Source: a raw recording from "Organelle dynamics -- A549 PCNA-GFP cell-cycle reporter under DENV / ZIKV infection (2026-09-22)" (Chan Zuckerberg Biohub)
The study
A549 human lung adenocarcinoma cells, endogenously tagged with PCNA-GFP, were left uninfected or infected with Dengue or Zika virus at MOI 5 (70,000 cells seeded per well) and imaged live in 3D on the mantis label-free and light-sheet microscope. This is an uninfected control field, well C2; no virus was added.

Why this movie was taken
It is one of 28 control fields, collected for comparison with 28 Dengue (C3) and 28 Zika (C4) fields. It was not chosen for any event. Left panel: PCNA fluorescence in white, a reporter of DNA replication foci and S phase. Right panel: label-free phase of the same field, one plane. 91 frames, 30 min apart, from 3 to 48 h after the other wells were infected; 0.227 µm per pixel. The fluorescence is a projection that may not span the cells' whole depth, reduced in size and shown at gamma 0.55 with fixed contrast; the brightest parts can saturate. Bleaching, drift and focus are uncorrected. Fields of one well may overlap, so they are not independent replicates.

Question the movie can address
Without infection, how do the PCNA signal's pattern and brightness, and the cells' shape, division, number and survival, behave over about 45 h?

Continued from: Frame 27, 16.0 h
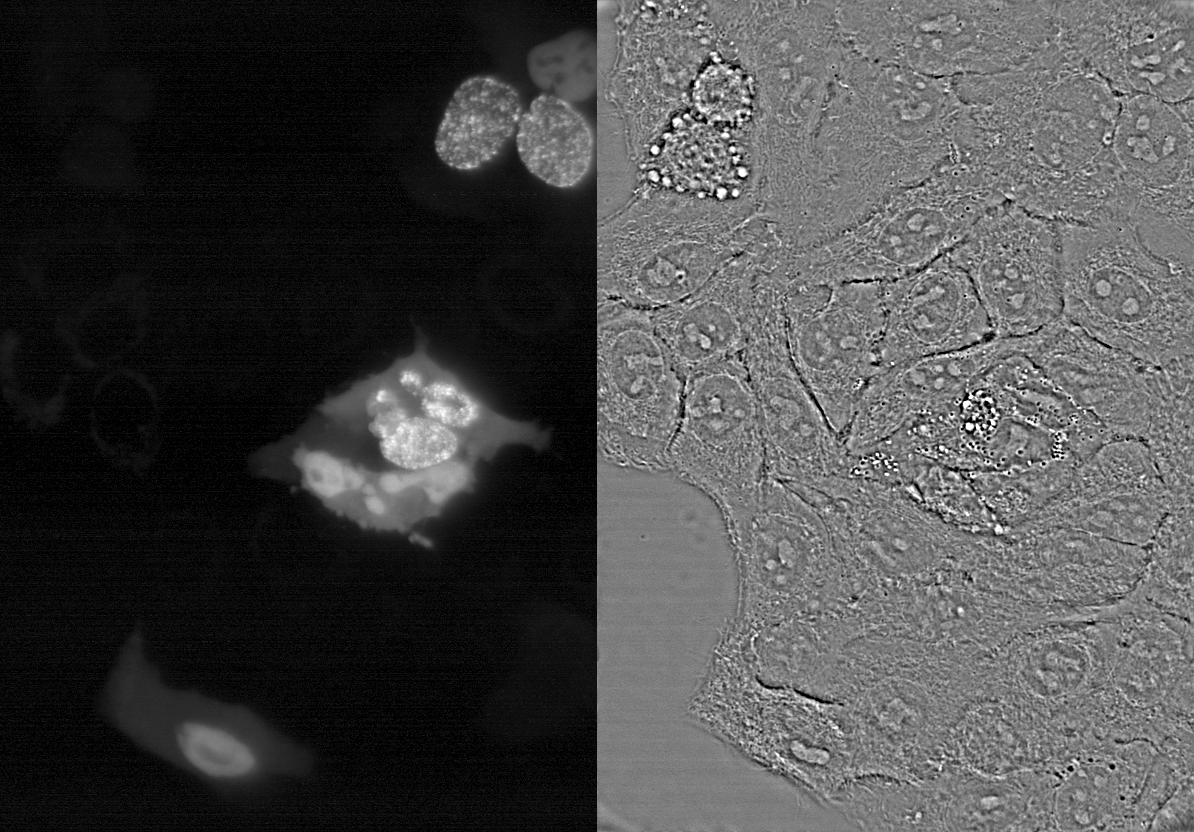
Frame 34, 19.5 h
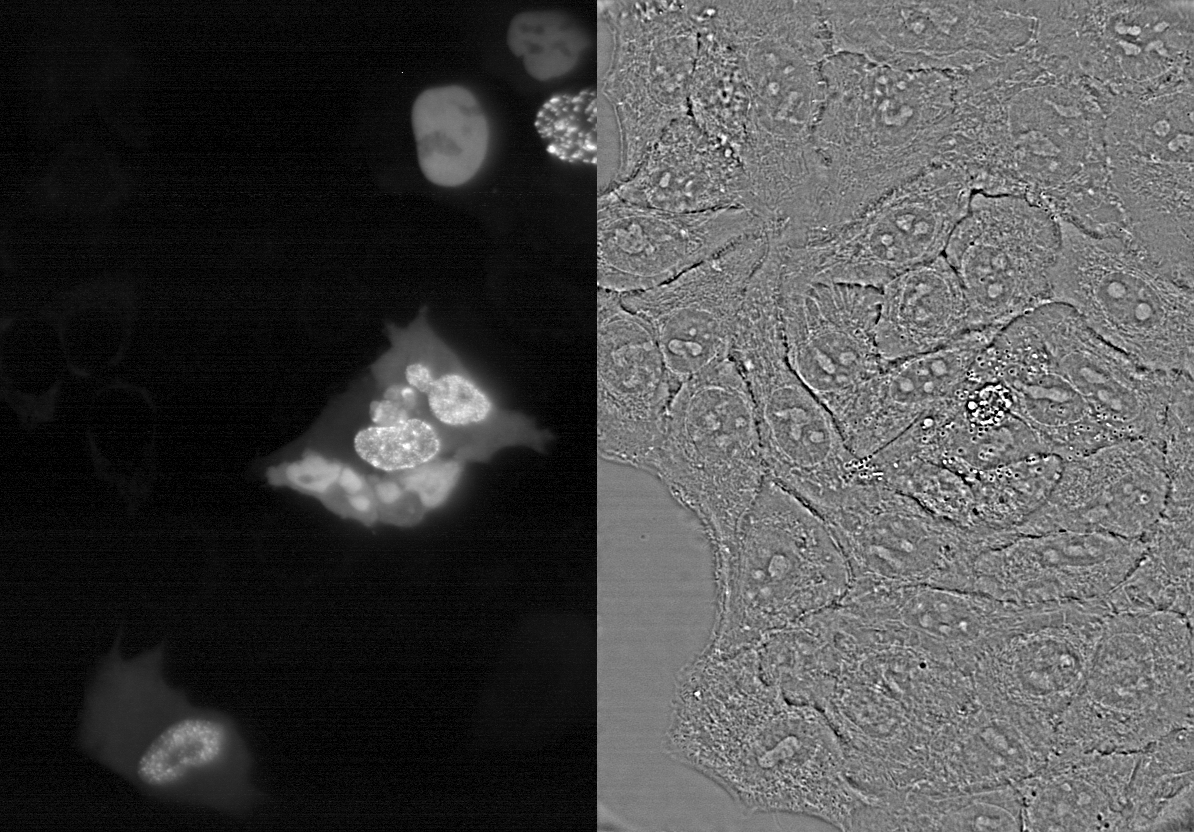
One of the upper pair completes DNA replication and enters G2. Its PCNA gathers into fewer, larger foci by 18.0 h, as expected when late-replicating heterochromatin is copied, dwindles to remnants at 18.5 h and is smooth around dark nucleoli by 19.0 h. Its S phase therefore lasted about 15 h, with the final unloading taking under an hour. Its partner keeps coarse late-S clusters, so two cells that started almost together are now finishing apart.

The lowest reporter cell, smooth for over 15 h, finally starts S: foci fill its nucleus by 19.0 h, so its long wait was G1 rather than G2. It kept remodelling its lamella throughout.

The central replicating nucleus shows fewer, larger foci, suggesting mid to late S, while its lobed neighbour remains in S. The post-mitotic pair still contains multiple rounded bodies.

The blebbing pair flattens and regains visible nucleoli, confirming division rather than apoptosis. Another non-reporter cell is spherical at 18.0 h and spreading by 18.5 h, probably after mitosis, though its daughters are not clearly resolved.

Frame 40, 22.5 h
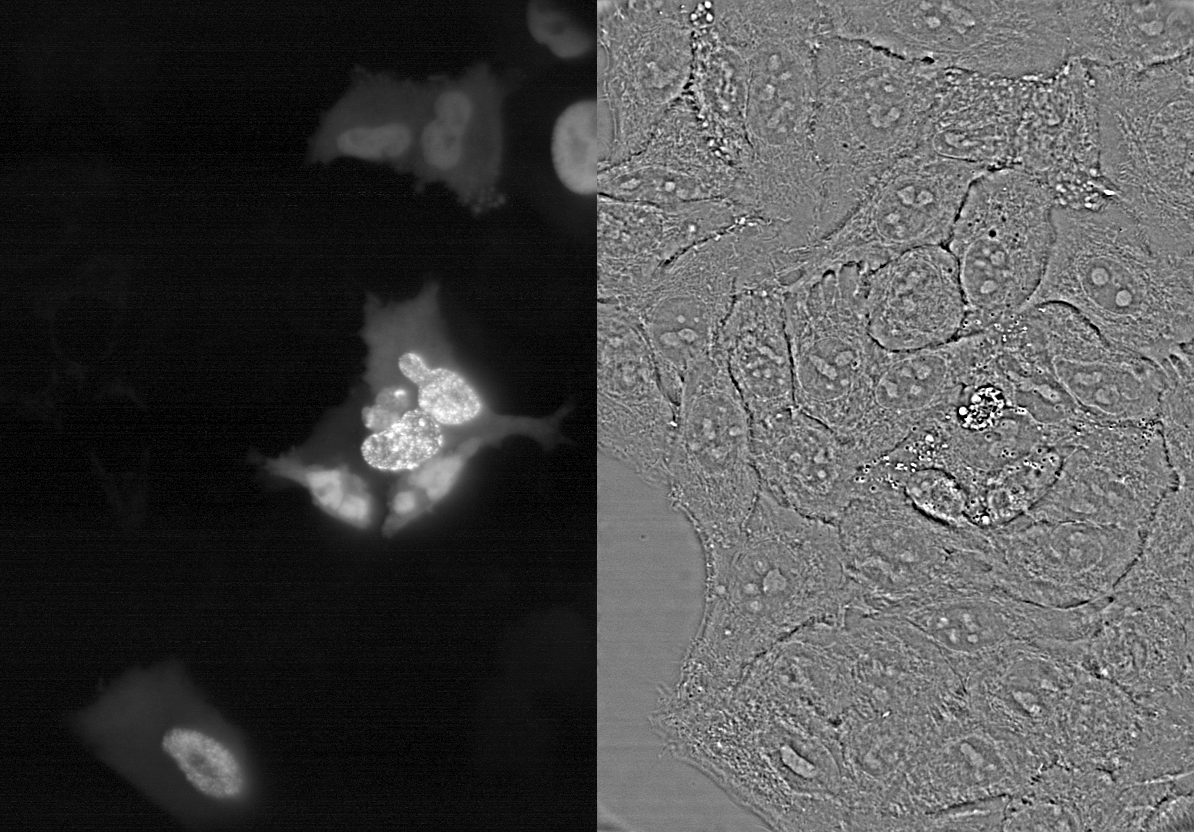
The upper cell that finished S by 19.0 h divides after a G2 of about 1.5 to 2 h. It is rounded by 21.0 h, with PCNA spread through the cell around a faint dark bar of probable metaphase chromosomes, and is two daughters by 21.5 h. By 22.0 h PCNA is re-concentrated in their nuclei, so import returns within about half an hour, though one nucleus looks lobed. Its partner keeps coarse foci until 20.0 h, has only remnants at 20.5 h and is smooth by 21.0 h, giving an S phase of roughly 17 h.

In the centre, both nuclei keep replicating. A neck now joins the side lobe to its nucleus, favouring a nuclear bud over a separate micronucleus. The slow-recovering daughters below pull apart, leaving a gap by 22.5 h, and stay compact and granular, so their health remains doubtful.

Two cells with little or no reporter also round by 21.0 h and divide by 21.5 h, flattening soon after. The lowest reporter cell remains in S.

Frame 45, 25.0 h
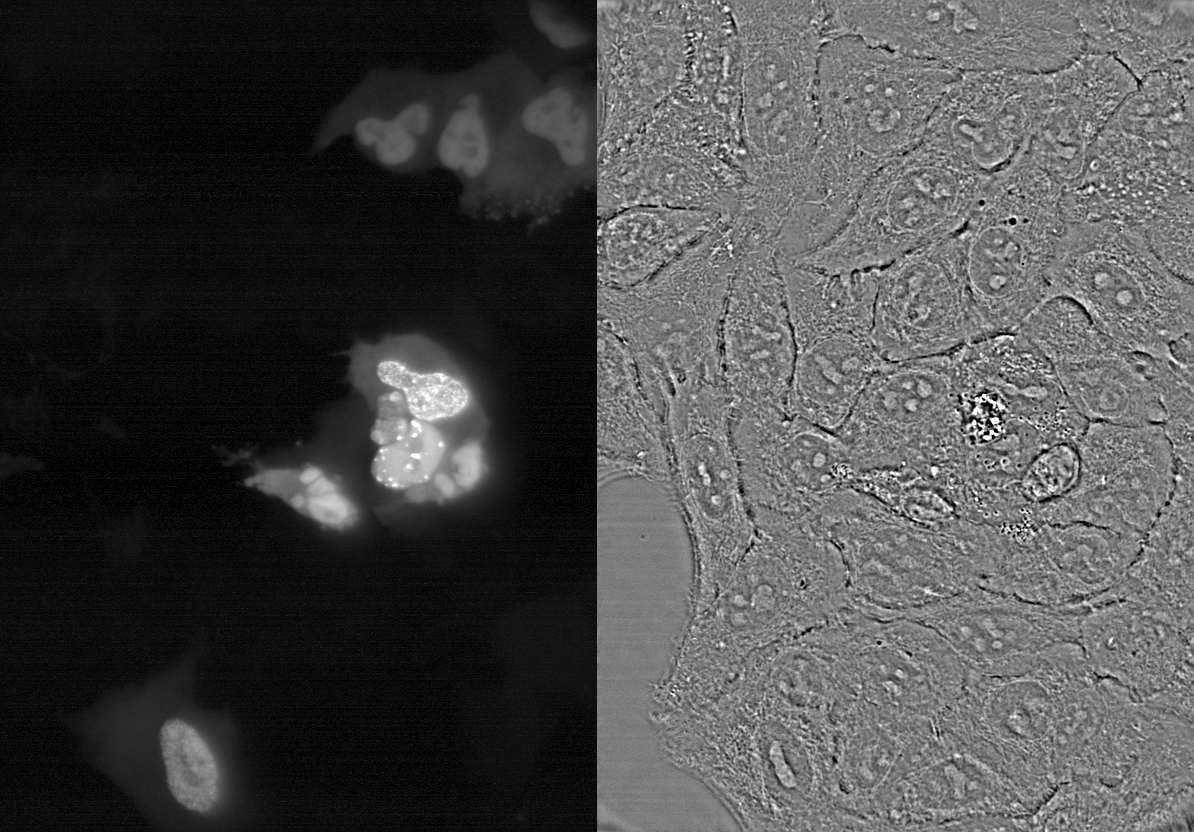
The central nucleus that began replicating at about 9 h is now finishing S phase. Its PCNA gathers into coarse, bright foci by 24.0–24.5 h, and by 25.0 h only scattered remnants stand out from a smooth nucleoplasm, so clamps are leaving the last replicated domains. Its S phase of about 16 h matches the 15–17 h of the upper pair, which further favours genuine replication over debris. Its budded neighbour still carries foci in both nucleus and bud, about 10.5 h after onset.

The upper pair's slower partner divides after a G2 of roughly 2 h. Its cell rounds and its PCNA disperses at 23.0 h, and by 23.5–24.0 h the daughter in view is spread with PCNA back in its nucleus. This daughter and the two from the earlier upper division have smooth but lobed nuclei, so irregular reassembly recurs here without virus.

Below the centre, both slow-recovering daughters contract. One keeps a long protrusion; the other becomes a compact, refractile oval by 24.0–24.5 h, suggesting weaker adhesion, though not proven death. A dim process beside it also retracts, but probably belongs to the budded cell. The lowest reporter cell stays in S with fine foci. A non-reporter cell is round at 24.0 h and respreading by 25.0 h, probably after mitosis.

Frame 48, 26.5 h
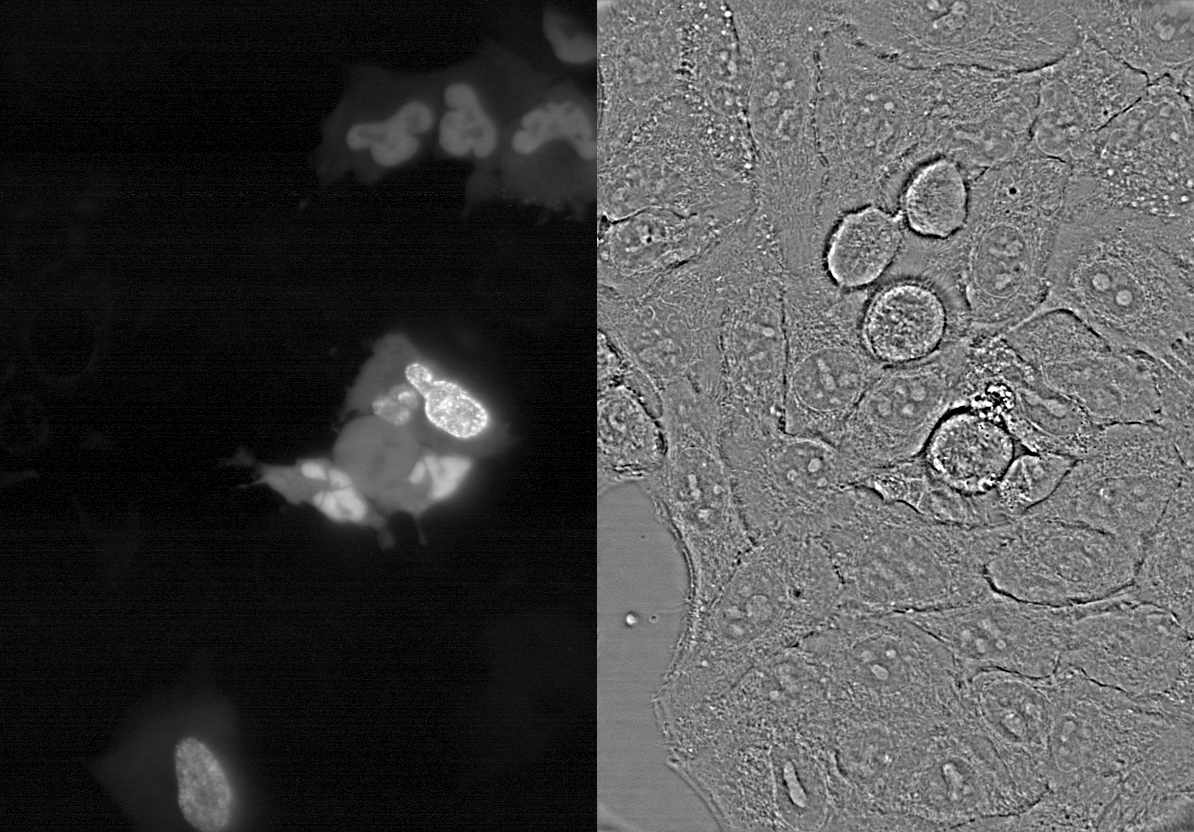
The central cell clears its last replication foci and enters mitosis after a short G2. PCNA is smooth by 25.5 h, still nuclear at 26.0 h and dispersed through a rounded cell by 26.5 h, with faint darker patches where condensed chromosomes probably exclude it. Its G2 lasted about 1 h, close to the 1.5–2 h of earlier cells, and this orderly entry supports normal S completion. The rounded cell leaves the dying body's granules outside its outline, against the budded cell, so my reading that it had engulfed them now looks doubtful.

The budded nucleus moves into a mid-S pattern, with PCNA lining its rim and gathering in interior patches about 12 h after onset. The slow-recovering daughters look flatter and more angular in phase, weakening the suggestion of failing adhesion, though their multiple bright bodies persist.

Non-reporter cells keep dividing: one, round at 26.0 h, is two daughters by 26.5 h, when another beside them has also rounded; a further cell at the border is round at 25.5 h, split at 26.0 h and then respreading. The upper daughters remain smooth and lobed; the lowest cell stays in S.

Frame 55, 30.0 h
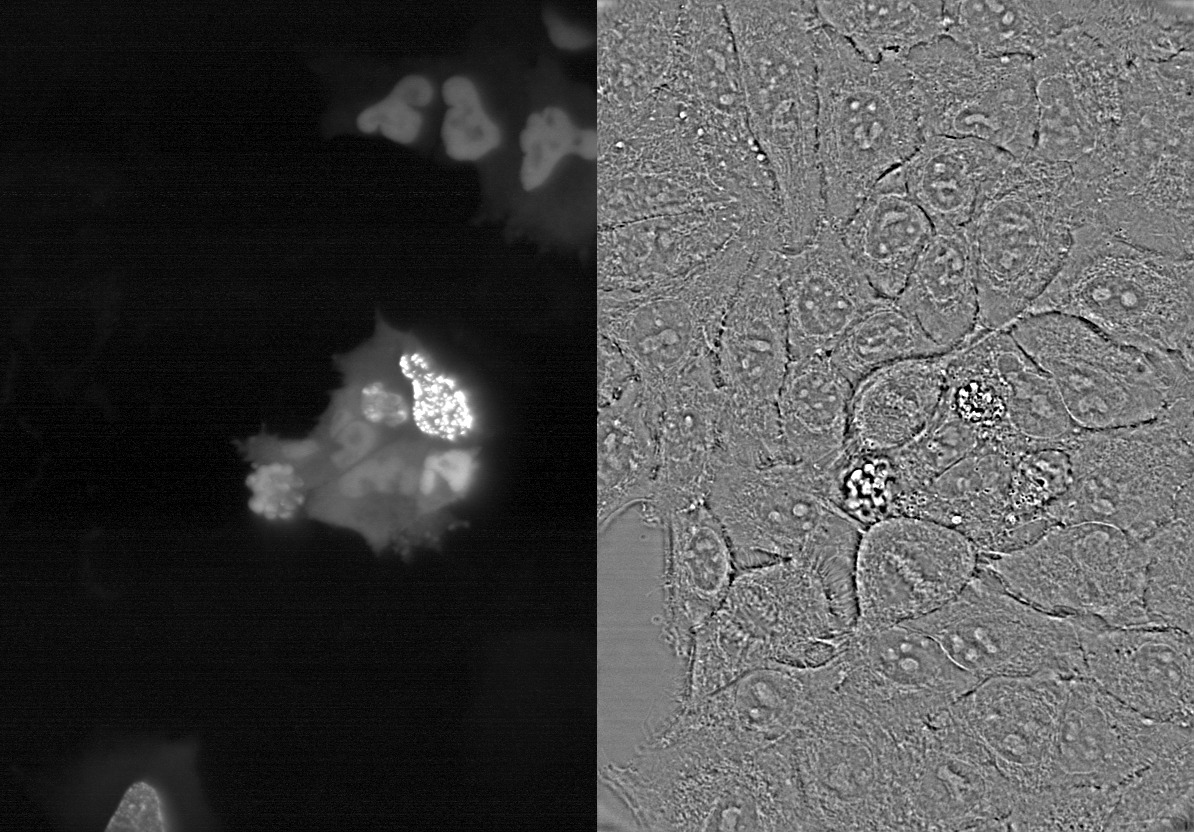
One of the slow-recovering daughters dies, about 21 h after its troubled division. It stays attached by a long protrusion until 28.5 h, rounds up by 29.0 h, and by 29.5–30.0 h breaks into a refractile cluster of PCNA-bearing blebs, which fits apoptosis. My reading at 26.5 h that its flattening weakened the case for poor health was too hopeful. An abnormal mitosis may have led to this death, but one cell cannot show cause. Its sister survives, compact and granular.

The rounded central cell divides by 27.0 h and spreads by 27.5 h. Its daughters' nuclei begin to stand out, faintly, by 28.0–28.5 h, so PCNA becomes visibly nuclear again about 1–1.5 h after division, later than the half hour seen in an upper pair. Each daughter's nucleus is broken into lobes or separate rounded bodies.

The budded nucleus reaches late S: its rim pattern breaks into large clusters by 30.0 h, about 15.5 h after onset. The bud changes with it, supporting shared nuclear contents.

Non-reporter cells keep dividing, including one at the free edge at 28.0 h; below the centre, another shows a probable metaphase plate.

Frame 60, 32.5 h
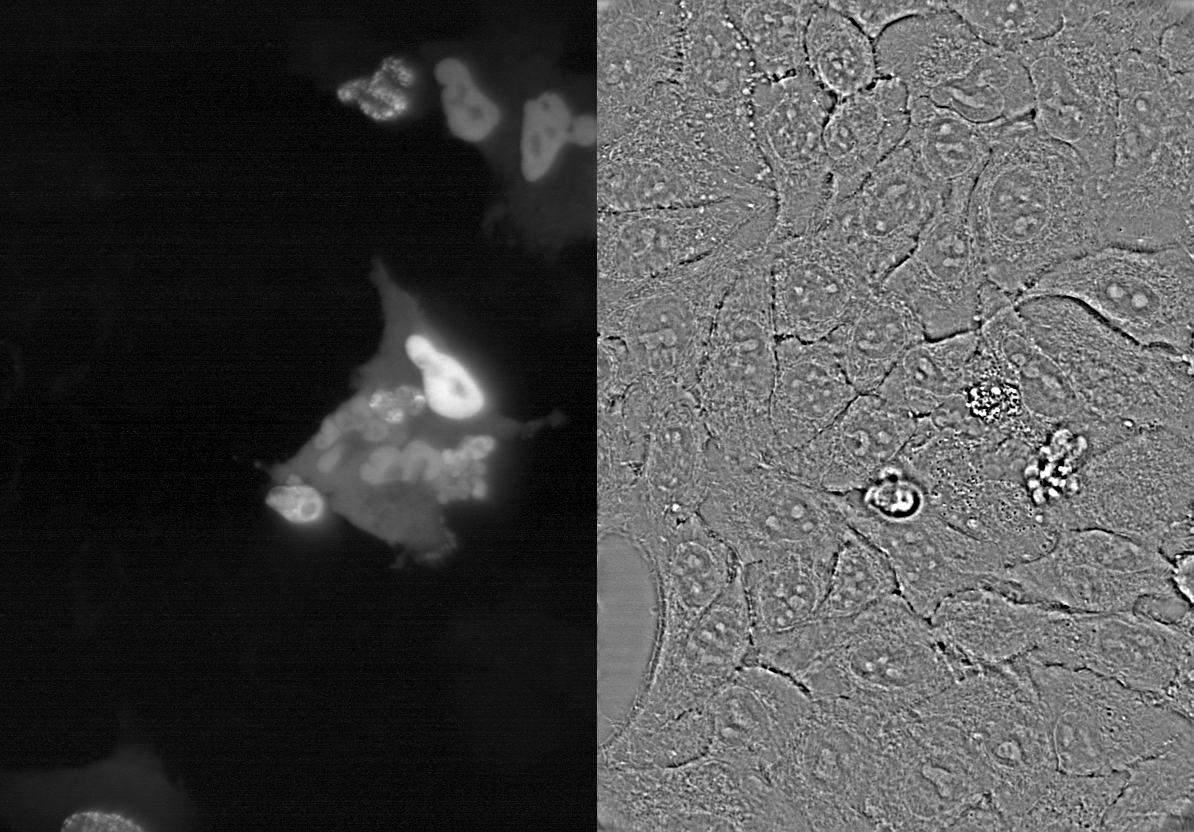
The budded nucleus completes replication and enters G2. Its large late-S PCNA clusters persist at 30.5 h, shrink to a few remnants by 31.0 h and are gone by 32.0 h, leaving a bright, even pool around a dark nucleolus. The bud clears in step, and the S phase of about 17 h is close to that of the other cells.

The surviving sister of the troubled mitosis now dies too. It is compact until 32.0 h, then breaks into refractile PCNA-bearing blebs by 32.5 h, about 3 h after the first. Both deaths favour a defect inherited from that division. The first corpse condenses from a bleb cluster into a rounded body.

One upper daughter enters S, its lobed nucleus gaining foci by 32.0 h after a G1 of about 10–10.5 h; its relatives stay smooth. Irregular nuclear shape therefore does not prevent replication. The central daughters' nuclei remain misshapen.

Below the centre, the metaphase cell has divided: it flattens by 30.5 h, and two daughter nuclei are visible by 31.0–31.5 h. The sheet narrows its open gap.

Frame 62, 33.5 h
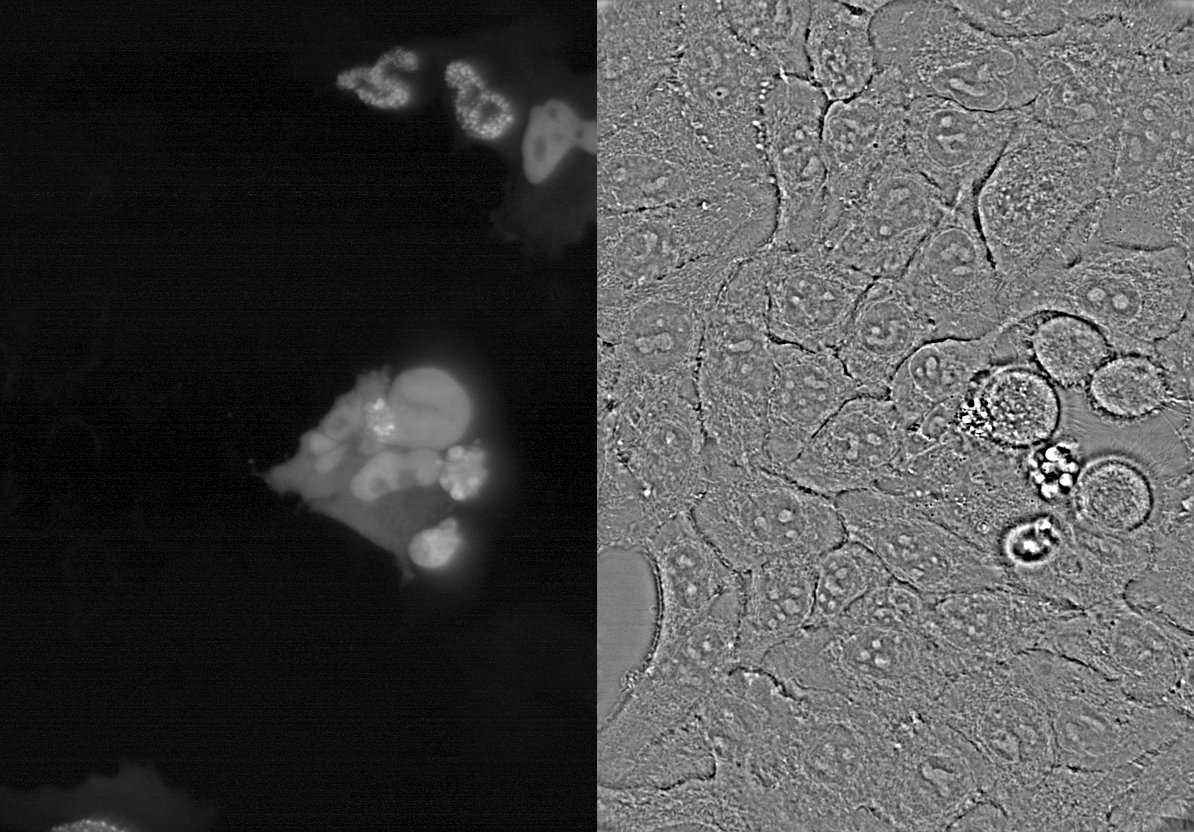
The budded cell enters mitosis, so its nuclear bud did not block completion of S phase or mitotic entry. Nucleus and bud remain intact at 33.0 h. By 33.5 h the cell is round, its PCNA diluted through the whole cell around a faint dark bar, probably metaphase chromosomes. G2 lasted about 1–1.5 h, like that of its neighbours. The old dying body's granules sit at the rounded cell's margin, so whether this cell ever engulfed them remains unresolved.

A second upper daughter begins replicating: its smooth, lobed nucleus fills with foci by 33.0 h, about an hour after its relative, while the third stays smooth. The central daughters remain without foci about 6.5 h after division, with misshapen nuclei, consistent with G1.

Two non-reporter cells are round at 33.0 h; one is two rounded daughters by 33.5 h, while the other stays round, probably still in mitosis. The first corpse shifts along the central cells' edge, suggesting loose attachment, and the second draws its blebs into a tighter cluster.

